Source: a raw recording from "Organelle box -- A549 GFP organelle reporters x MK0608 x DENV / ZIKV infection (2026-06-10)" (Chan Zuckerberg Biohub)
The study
Live human lung adenocarcinoma A549 cells carrying one GFP organelle marker and one mCherry virus reporter are filmed with or without dengue or Zika virus, and with MK-0608, an inhibitor of viral genome replication, or its solvent DMSO.

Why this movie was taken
It is one of 16 fields of the Zika plus DMSO well; uninfected and MK-0608 wells with the same marker serve for comparison. Top left: GFP-G3BP1, a stress-granule marker (maximum projection, perhaps not the cells' whole depth). Top right: label-free phase, one plane. Bottom left: mCherry pAL17, a Zika translocation sensor; from general knowledge, such sensors are anchored in the endoplasmic reticulum and move into the nucleus once cut by the viral protease. Bottom right: merge, GFP green, mCherry magenta. Spinning-disk confocal, 0.352 µm per pixel. Only 4 frames, at 0, 6, 12 and 18 h after the first; filming began a few hours after virus was added (exact delay and dose not given), so cells can move, divide or detach unseen. Contrast is fixed, gamma 0.7; bright parts can saturate. Bleaching, drift and focus are uncorrected. Fields of one well may overlap and are not independent replicates.

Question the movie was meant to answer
Do the distributions of G3BP1 and the Zika sensor, and the cells' appearance, change over 18 h in this virus-exposed well, in which cells, and when?

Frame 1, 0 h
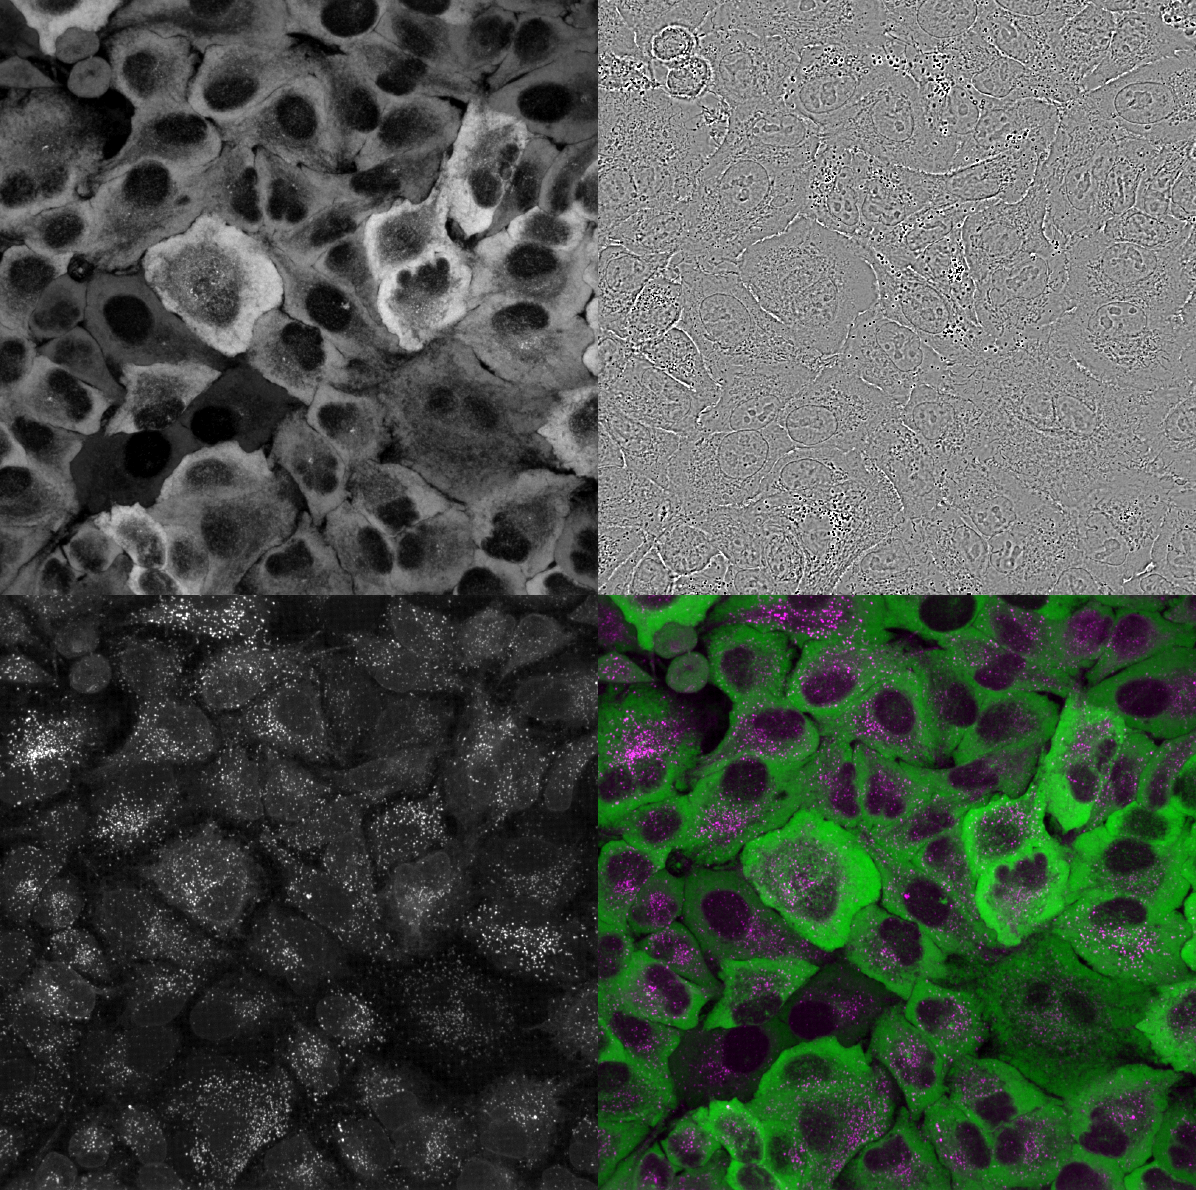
These A549 lung epithelial cells form a nearly confluent sheet in which Zika virus may be starting to replicate. G3BP1 is an RNA-binding protein that normally stays dispersed in the cytoplasm. When stress or the double-stranded-RNA sensor PKR stalls translation, it condenses with untranslated mRNA into stress granules. In other work, flaviviruses often suppress this response, so infection need not produce granules. Zika translates its polyprotein at the endoplasmic reticulum, where its NS2B-NS3 protease should also cut the sensor and free mCherry to enter the nucleus. The movie thus asks which cells acquire protease activity, and whether G3BP1 condenses or the cells sicken.

At this point most cells look unstressed. G3BP1 is diffuse and largely excluded from nuclei, and its level varies widely between neighbours, probably reflecting uneven transgene expression. A few cells hold tiny specks near the nucleus, too sparse to call a stress-granule response. The sensor gives a faint cytoplasmic haze plus many puncta, probably mCherry accumulating in lysosomes or as aggregates. Nuclei stay dim, so no cell shows clear cleavage, although low-level cutting cannot be excluded. Most cells are flat, with visible nucleoli; some have lobed or multiple nuclei, and two rounded cells could be dividing or detaching.

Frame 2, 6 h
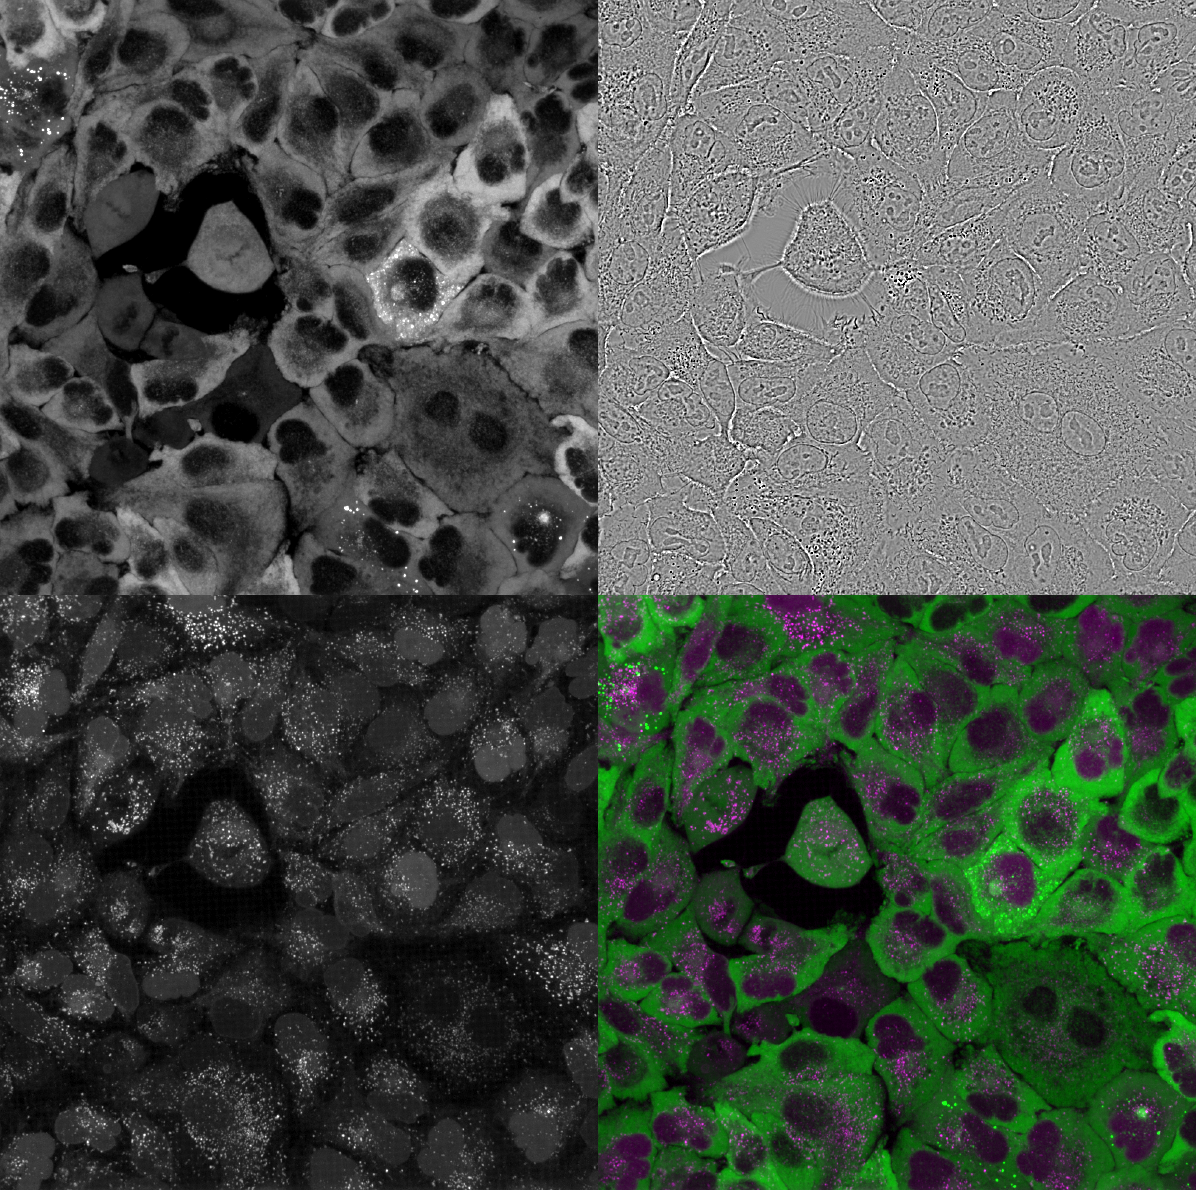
Many cells now appear to contain active viral protease. Their nuclei, dim at 0 h, have become smooth, mCherry-filled discs brighter than the surrounding cytoplasm, as expected if NS2B-NS3 has cut the sensor. The typical nuclear-to-cytoplasmic ratio has risen from about 1.1 to 1.5, while two uninfected fields stay at 1.0-1.2, so most of this rise is probably linked to the virus. The timing is uneven: the large binucleate cell still has dark nuclei.

G3BP1 has condensed in only about four cells, forming bright cytoplasmic granules typical of stalled translation. One has among the brightest sensor nuclei, so PKR sensing of viral RNA is a plausible trigger. Two also hold a G3BP1-rich juxtanuclear patch, possibly near a replication site. Most sensor-positive cells keep G3BP1 diffuse, so granules do not simply follow cleavage; viral suppression or brief granules missed between frames could explain this.

The sheet is still dividing. At least four cells have condensed chromosomes that exclude G3BP1: two show metaphase-like plates, and an adjoining pair, each with a chromosome bar, may be sisters. G3BP1 fills the rest of each cell, as expected once the nuclear envelope has broken down. One metaphase cell has rounded up, leaving retraction fibres across a new gap, so this gap need not mean virus-induced death.

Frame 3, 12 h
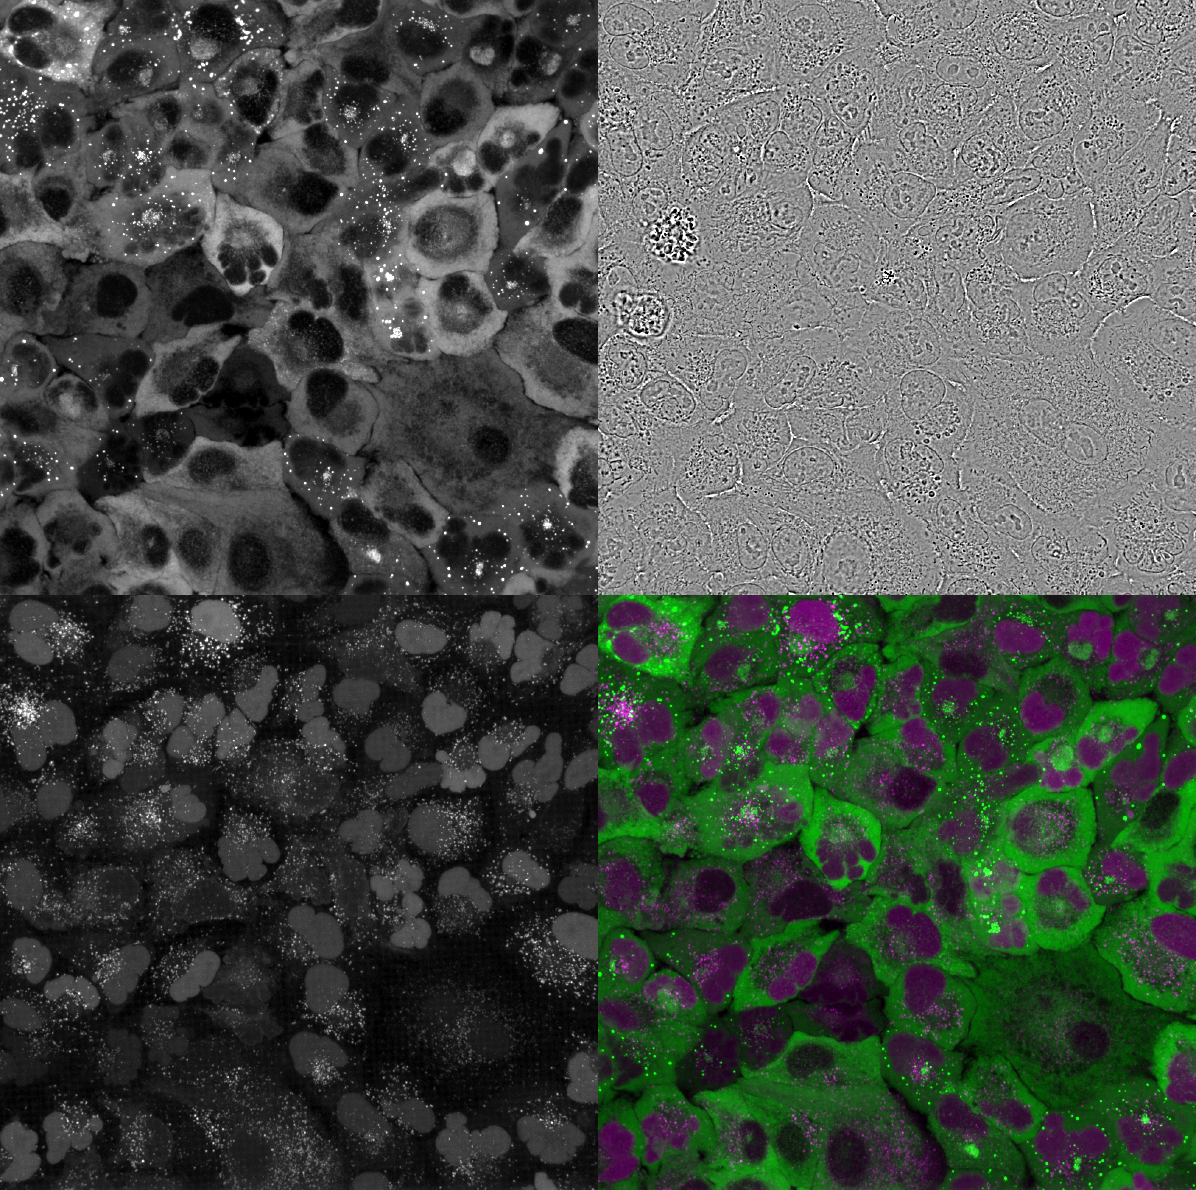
The stress response has spread from about four cells to roughly thirty. G3BP1 now forms granules in cells throughout the sheet, often scattered puncta plus a tight cluster beside the nucleus. Sensor-filled nuclei are also commoner, and they stand out partly because the cytoplasmic haze has cleared: the typical nuclear-to-cytoplasmic ratio has doubled, from 1.5 to 3.0, consistent with rising viral protease activity. Most granule-bearing cells have such nuclei, so translation arrest, perhaps through PKR, seems to follow infection, though many sensor-positive cells still lack granules. The giant binucleate cell keeps G3BP1 diffuse, yet both its nuclei now exceed its very faint cytoplasm in sensor, so cleavage has probably begun there. A group of large, flat cells shows neither change clearly.

Many clusters sit in the hollow of a bent or lobed nucleus. In other work, Zika builds a replication compartment against the nucleus [PMC13517270], and G3BP1 colocalises with viral double-stranded RNA [PMC6613768]; but lobed nuclei were present at 0 h and also occur in uninfected wells, and no marker here shows replication.

The gap has closed, supporting mitotic rounding and respreading. Beside it lie two cells with unfilled nuclei and diffuse G3BP1, possibly daughters of the 6 h divisions. Two rounded, heavily blebbed cells now resemble dying cells, but whether they are infected is unclear.

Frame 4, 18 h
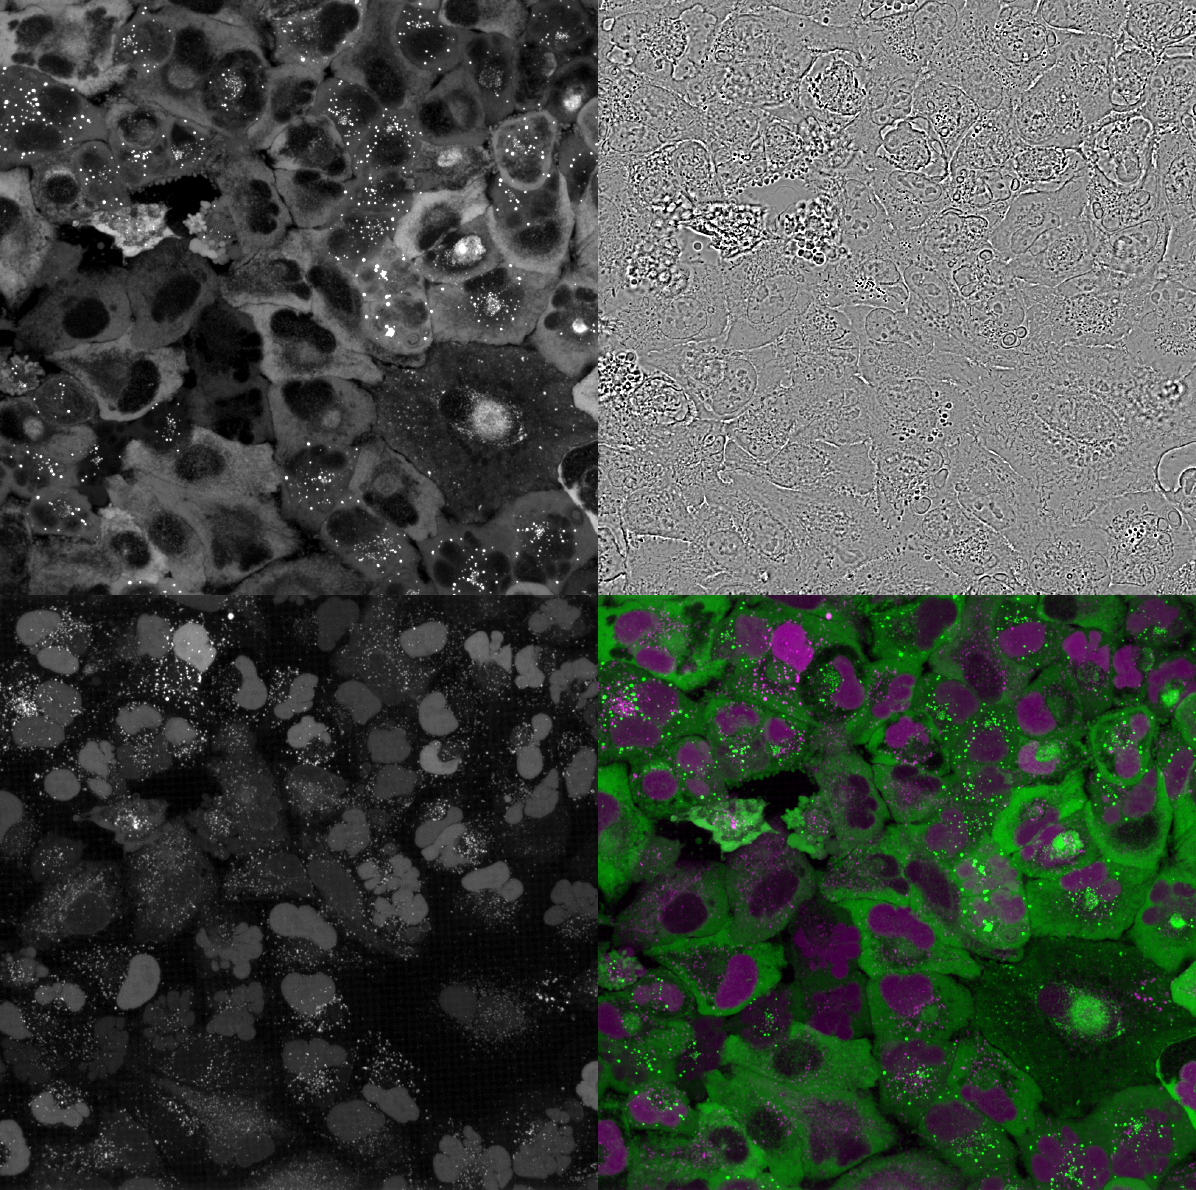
The G3BP1 response now reaches the giant binucleate cell, which at 12 h kept it diffuse. A patch about 14 µm across and many fine cytoplasmic puncta have appeared while the surrounding cytoplasm has dimmed, so existing G3BP1 has probably been redistributed. The patch lies against one nucleus and apparently over the second. Sensor in the clearer nucleus has nearly doubled since 12 h and the cytoplasm is almost empty of haze, so this cell has evidently cleaved its sensor; the nucleus looks faint only because the cell expresses little. Vacuoles now crowd around its nuclei.

Elsewhere both responses level off: granule number and the typical nuclear-to-cytoplasmic sensor ratio (about 3) hardly change. Some cells still convert. Two G3BP1-poor neighbours with deeply lobed, dim nuclei at 12 h now have sensor-filled ones, yet keep G3BP1 diffuse. The adjacent pair with unfilled nuclei and the large flat cells remain largely unresponsive. Several cells now concentrate G3BP1 in a compact patch within the nuclear hollow. This fits association with a viral replication site, though sustained stress-granule clustering could look similar.

Cell damage is clearer: shrunken, blebbed cells border a new gap where a granule-bearing cell and a bright lobed-nucleus cell lay at 12 h, and another blebbed cell retains G3BP1 granules. These probably died after infection, since two uninfected fields show no such clusters, but identities are uncertain across six hours.

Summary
Zika virus translates its polyprotein at the endoplasmic reticulum, and its protease should cut the sensor there and free mCherry to enter the nucleus. Stalled translation, perhaps triggered by PKR sensing viral RNA, condenses G3BP1 with mRNA into granules. At 0 h, nuclei were dim, G3BP1 was mostly diffuse and the sheet nearly confluent. By 6 h many nuclei held sensor, but only about four cells had granules, while at least four neighbours were in mitosis. By 12 h sensor-filled nuclei were commoner, the cytoplasmic haze had cleared, and about thirty cells had granules, often with a juxtanuclear cluster. By 18 h both responses had levelled off, although a few late cells converted, several cells held compact G3BP1 patches, and the giant binucleate cell had joined them. A few large flat cells and one adjacent pair kept diffuse G3BP1 and unfilled nuclei. Blebbed, shrunken cells appeared at 12 h and bordered a gap at 18 h. The population thus probably passes from protease activity to a G3BP1 response and, in a few cells, death.

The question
The movie answers it largely. All three readouts change. The typical nuclear-to-cytoplasmic sensor ratio goes from about 1.1 at 0 h to 1.5, 3.0 and 3.1; G3BP1 condenses in a few cells at 6 h and in many at 12 and 18 h; degenerating cells are clearest at 18 h. A second field of this well follows the same course. Two uninfected DMSO fields stay at 1.0-1.2, with no granule wave and no clusters of blebbed cells, so the changes are probably due to virus. Two Zika fields given MK-0608 reach only about 1.5 at 12 h and 2.1 at 18 h, with granules appearing in a minority of cells at 18 h: the drug appears to delay and weaken the response without abolishing it. Most granule-bearing cells have sensor-filled nuclei, but many sensor-filled cells lack granules. Six-hour gaps hide the order within most single cells and blur identities, each condition here is one well, and an independent infection marker would show which cells are infected.

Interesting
1. G3BP1 forms two kinds of assembly: scattered granules and a compact patch in the nuclear hollow (clearest at 18 h). In other work G3BP1 colocalises with Zika double-stranded RNA [PMC6613768], so the patch may mark a replication site, or clustered granules. I am confident of the pattern, not its identity; staining for double-stranded RNA, NS3 and eIF3 or poly(A) RNA would separate these.

2. Granules may be long-lived. A lobed-nucleus cell holds coarse granules in nearly the same place at 12 and 18 h, and granules occupy a similar area near the edge of the field from 6 to 18 h. This suggests sustained translation arrest, but repeated assembly is possible. Confidence is moderate; imaging every 10 minutes, with puromycin labelling and PKR knockout, would test it.

3. Cells differ in when they respond. In the giant cell sensor begins to fill the nuclei by 12 h, before G3BP1 condenses by 18 h; two G3BP1-poor neighbours fill their nuclei only by 18 h and still lack granules; an adjacent pair, possibly daughters of a 6 h division, shows neither. Later infection, slower replication or resistance could explain this. Confidence in the order is moderate for the giant cell and low for the causes; staining for viral envelope, with the sensor scored against each cell's own cytoplasm, would tell.

